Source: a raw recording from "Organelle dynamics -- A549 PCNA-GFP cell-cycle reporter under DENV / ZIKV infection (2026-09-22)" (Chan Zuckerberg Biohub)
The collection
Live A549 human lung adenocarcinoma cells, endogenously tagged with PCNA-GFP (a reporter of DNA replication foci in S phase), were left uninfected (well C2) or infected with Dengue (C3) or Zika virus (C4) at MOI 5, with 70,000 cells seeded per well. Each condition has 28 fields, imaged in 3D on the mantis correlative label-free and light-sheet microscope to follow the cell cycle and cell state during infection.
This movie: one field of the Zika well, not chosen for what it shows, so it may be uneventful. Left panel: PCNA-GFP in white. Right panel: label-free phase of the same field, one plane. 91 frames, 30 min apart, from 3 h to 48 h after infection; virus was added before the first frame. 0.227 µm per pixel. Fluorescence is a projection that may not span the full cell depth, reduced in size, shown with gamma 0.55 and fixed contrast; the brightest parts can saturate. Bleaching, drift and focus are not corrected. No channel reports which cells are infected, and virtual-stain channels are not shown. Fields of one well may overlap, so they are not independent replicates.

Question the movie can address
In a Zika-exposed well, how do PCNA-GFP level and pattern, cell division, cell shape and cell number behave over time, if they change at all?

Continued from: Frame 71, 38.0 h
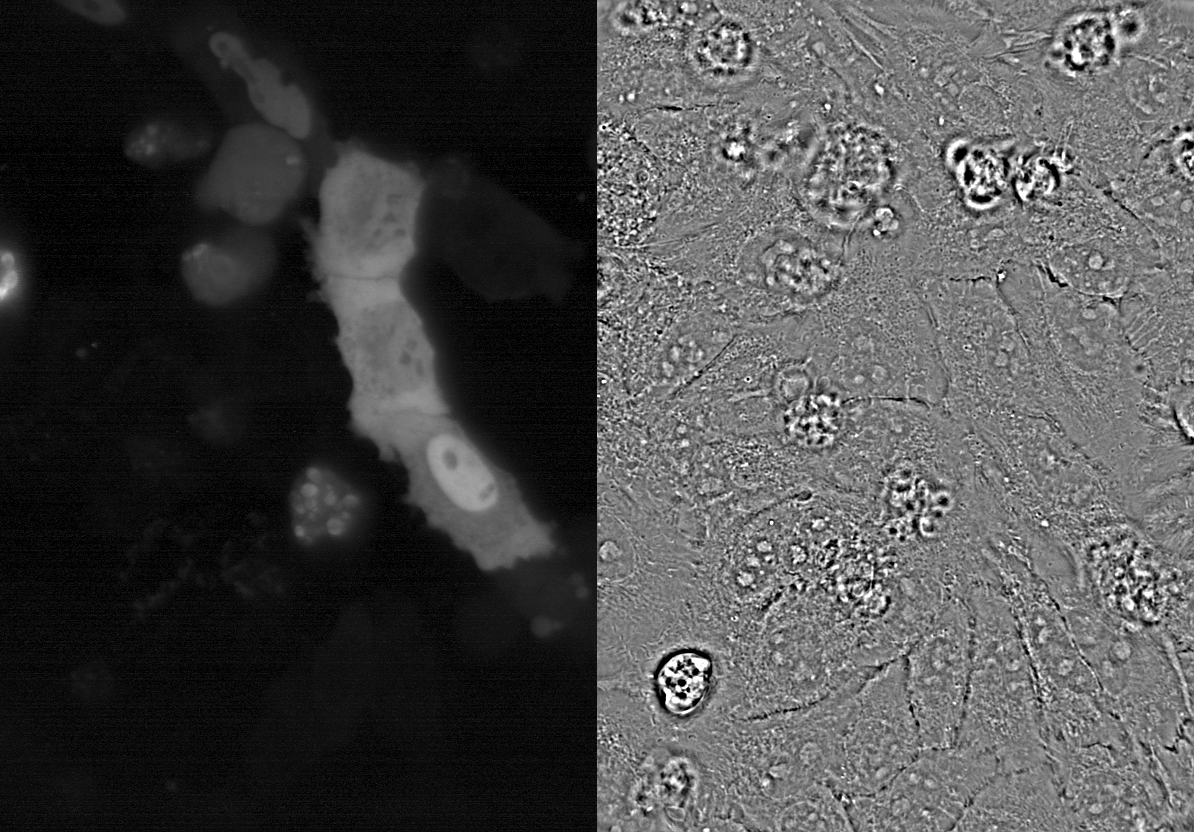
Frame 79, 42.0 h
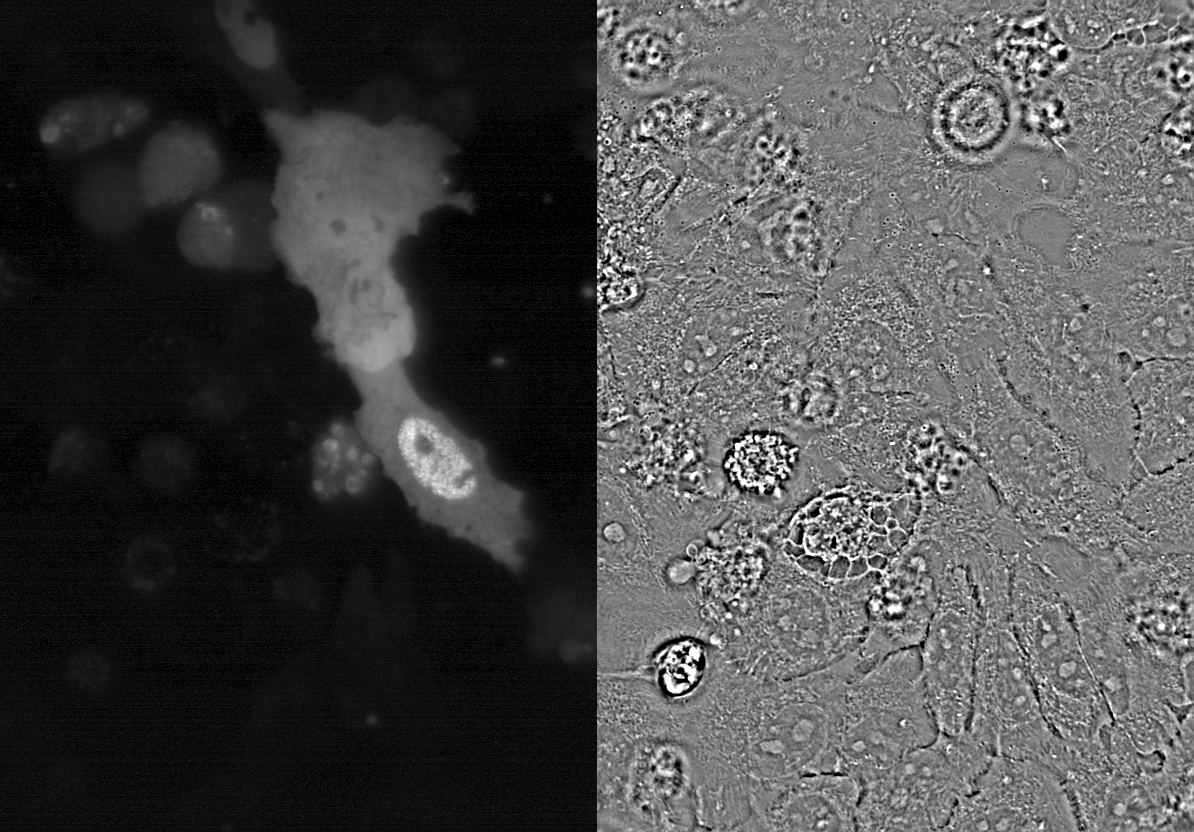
The tagged cell below the two daughters crossed from G1 into S phase. Its PCNA was smooth at 39.5 h, gathered into bright clumps by 40 h and became finer, denser foci by 42 h, the early-S course seen before. Born near 15.5 h, it had waited about 24 h, and its high cytoplasmic PCNA did not prevent clamp loading.

The daughters still lack PCNA-rich nuclei seven hours after division. The lower one's nucleus, now outlined around its nucleoli, only about equals or slightly exceeds its cytoplasm, so slow recovery alone is less likely and defective import or retention more so. The upper one spreads a lamella while the lower contracts; the boundary between them has faded, perhaps through overlap.

The weakly tagged cell beside them rounded by 40 h and remains smooth and round at 42 h without dividing, possibly a prolonged mitosis.

Two adjacent untagged lower-middle cells filled with vacuoles and met different fates. One shows vacuoles from about 39.5-40 h and is a honeycomb around a dense centre by 42 h; its neighbour was packed with bubbles at 40.5 h and had broken down by 41.5 h. A further cell collapsed into blebs. Zika can cause massive ER-derived vacuolation and paraptosis-like death in other cells (PMC6971992); that fits, but infection and vacuole origin remain unproven.

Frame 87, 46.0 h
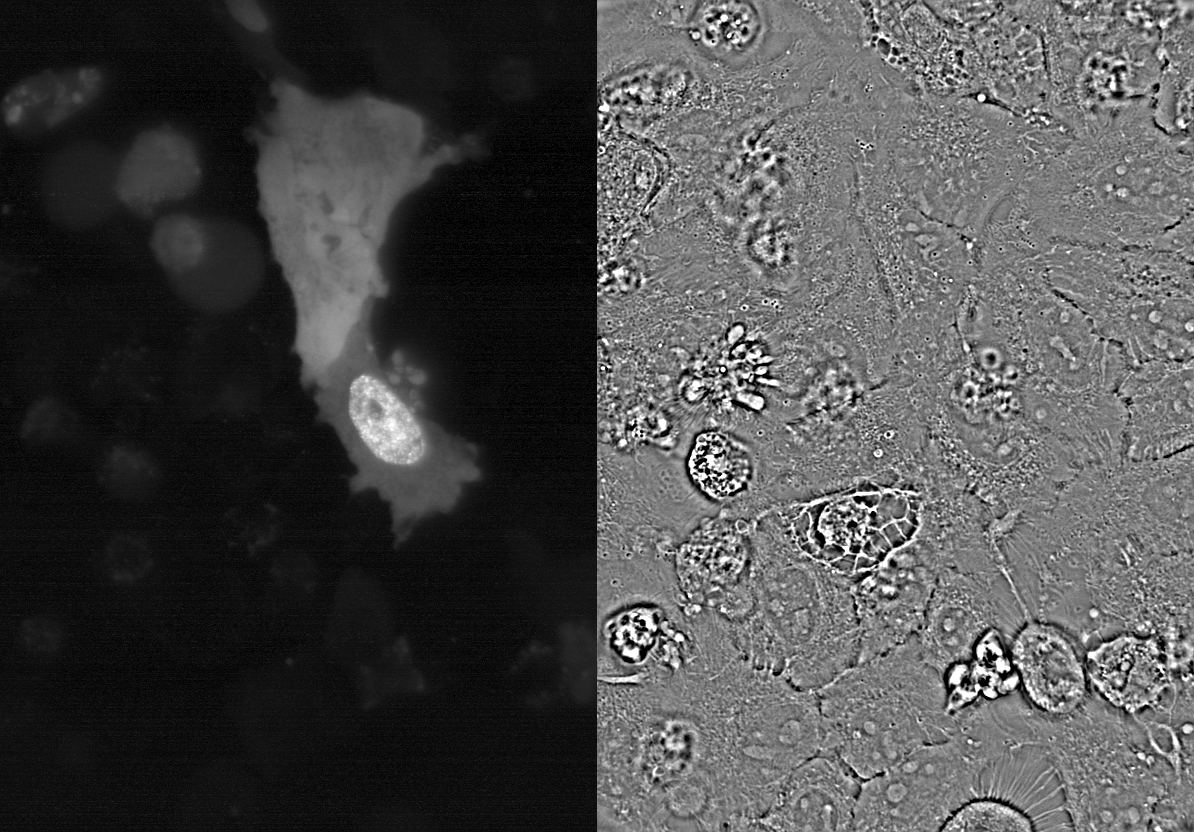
The replicating tagged cell keeps copying its DNA despite the deaths around it. About six hours into S phase, its PCNA remains in dense foci, now with brighter internal patches, suggesting approach to mid-S. It also crawls past a PCNA-bright corpse, whose fragments re-emerge on its other side, so no engulfment is evident.

The two bright daughters still have no PCNA-rich nuclei 11 hours after division, strengthening the case for lasting failure of import or retention. The lower one narrows into a tail, and their boundary is unresolved.

The rounded cell near the upper daughter stayed round until 43.5 h, about 3.5 h in all, then flattened by 44-44.5 h. Only one weakly tagged body is visible afterwards, which favours mitotic slippage over division, though cells overlap there. Clear vacuoles line its margin or a neighbour's from about 44 h. An elongated untagged cell blebbed by 43.5 h, and another cell collapsed at 46 h. Two cells beside the first corpse have retracted, and one below has rounded with retraction fibres, possibly entering mitosis.

The honeycomb cell keeps its vacuoles for four hours as its outline becomes angular, whereas the neighbour that vacuolated beside it was already lost. That is compatible with Zika-linked vacuolation but does not prove infection.

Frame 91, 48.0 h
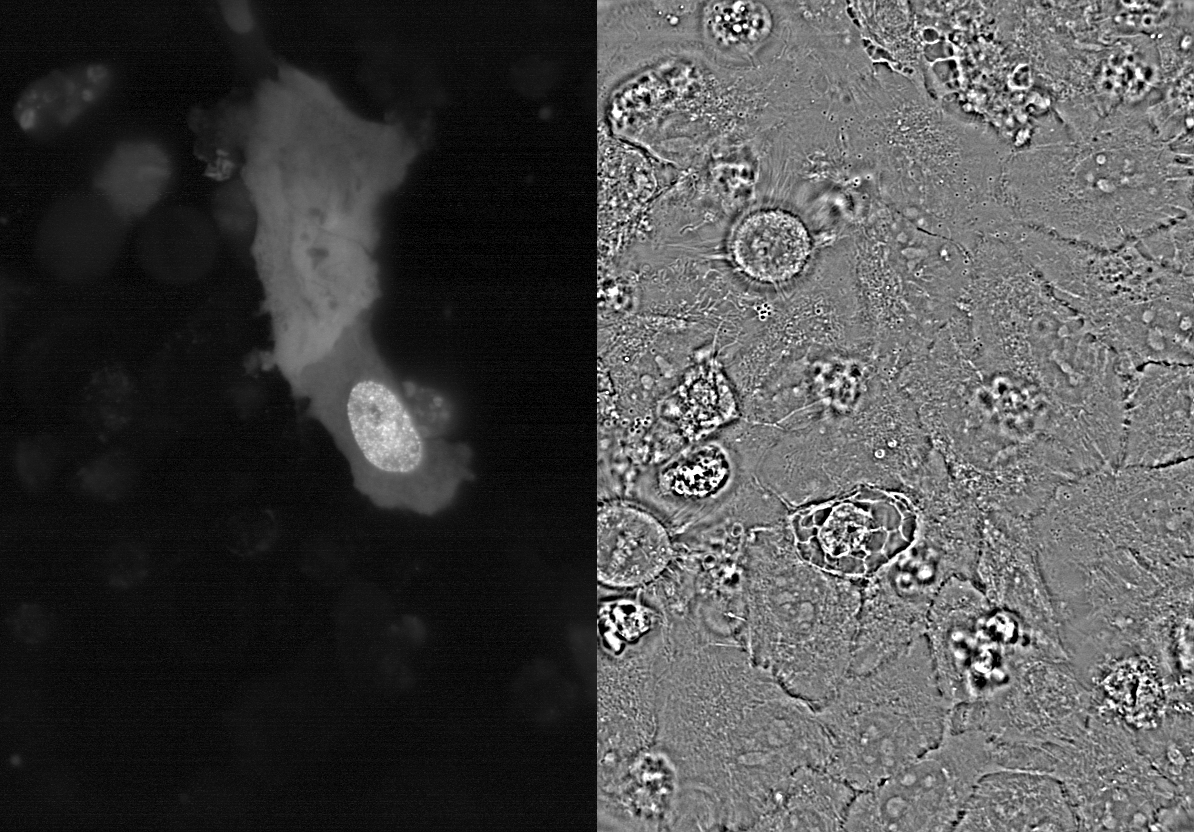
The last tagged S-phase cell is still replicating at 48 h, about eight hours after entry. Its patchy PCNA foci have become finer and more separate in a slightly rounder nucleus, so the clamp is still changing sites rather than frozen; late S has not been reached. The two bright daughters still lack PCNA-rich nuclei 13 hours after division, although a thin boundary between them is visible again from 46.5 h, confirming two cells.

Untagged cells keep dividing. Of the two retracted cells by the corpse, the oval one split into two adjoining cells by 46.5 h, which respread by 47 h, while its neighbour became granular, probably dying. One at the upper left contracted by 47.5 h and is a ball with retraction fibres at 48 h, probably entering mitosis, as is another at the left edge. At the top, the weakly tagged cell that had flattened after its long rounding collapsed into blebs by 48 h, with large clear vacuoles at its border beforehand.

The honeycomb cell has shrunk slightly but kept its vacuoles for six hours. Late deaths, extensive vacuolation and poor nuclear PCNA recovery fit Zika, and three uninfected fields of the same experiment keep closed sheets with few corpses to 48 h. Without an infection marker, though, no single cell's fate here can be assigned to virus.

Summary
PCNA-GFP follows the cell cycle in the tagged A549 cells. The clamp is smooth in G1 and G2, gathers on DNA in S phase as clumps, then fine foci, then a few large foci, and spreads through the cell when the envelope opens at mitosis. Several cells ran this sequence after virus exposure. One finished S by 6 h and divided at 7.5-8 h. Another replicated from about 8 to 20 h and divided near 22 h. Untagged cells spread and divided, including several at once near 12 h, nearly closing the sheet by 15 h. The first clear tagged deaths were the 8 h daughters, at 17.5 and 18.5 h. From about 30 h blebbing deaths became more frequent, taking one cell in S by 33 h and another after about eight hours in G2 by 35 h. One cell divided near 35 h, but its daughters never rebuilt PCNA-rich nuclei. Another entered S at 40 h and was still replicating at 48 h, among corpses and vacuolated cells.

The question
The movie answers partly. PCNA patterns cycled normally in most tagged cells early on (3-23 h), with S lasting roughly 12-15 h in three cells, and S entry still occurred at 40 h. Brightness is less informative, because release at mitosis redistributes the clamp and bleaching is uncorrected. Division continued throughout, from 4-5 h to 46.5 h. Cells first spread (3-15 h); later many rounded, blebbed or vacuolated (30-48 h). I did not count cells: division and migration offset losses, but intact tagged cells clearly became fewer between 28 and 48 h. Three uninfected fields of the same experiment kept closed sheets with few corpses to 48 h, and a second field of the Zika well also accumulated corpses, so the late deaths go with the Zika well. One well per condition and no infection marker still leave the cause of any single death open.

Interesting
First, the 35 h daughters kept nuclear PCNA at about 0.7-1.3 times the cytoplasmic level for as long as their nuclei could be outlined, up to about 12-13 hours, whereas the 8 h and 22 h daughters and uninfected daughters reached roughly twofold within about an hour. This suggests defective import or retention. I am confident of the pattern, not the cause; an NLS reporter, nucleoporin and lamin staining, and viral antigen staining would test it.

Second, sisters born near 8 h died about an hour apart. A shared inherited cause is possible, but their lobed nuclei are weak evidence for a mitotic fault, because uninfected daughters with similar nuclei survived for over 20 hours. Confidence is low to moderate, from one pair. Lineage tracking across wells, with caspase and viral antigen staining, would separate these.

Third, vacuolation took different courses. One cell's round vesicles (25-30 h) largely vanished, and similar vesicles form in uninfected fields. Two neighbours near 40 h filled with vacuoles: one broke down within about an hour, while the other stayed a honeycomb to 48 h. The latter pattern resembles the ER-derived vacuolation described for Zika (PMC6971992). Confidence that these are different processes is low to moderate; an ER marker, fluid-phase dextran and viral antigen staining would distinguish them.

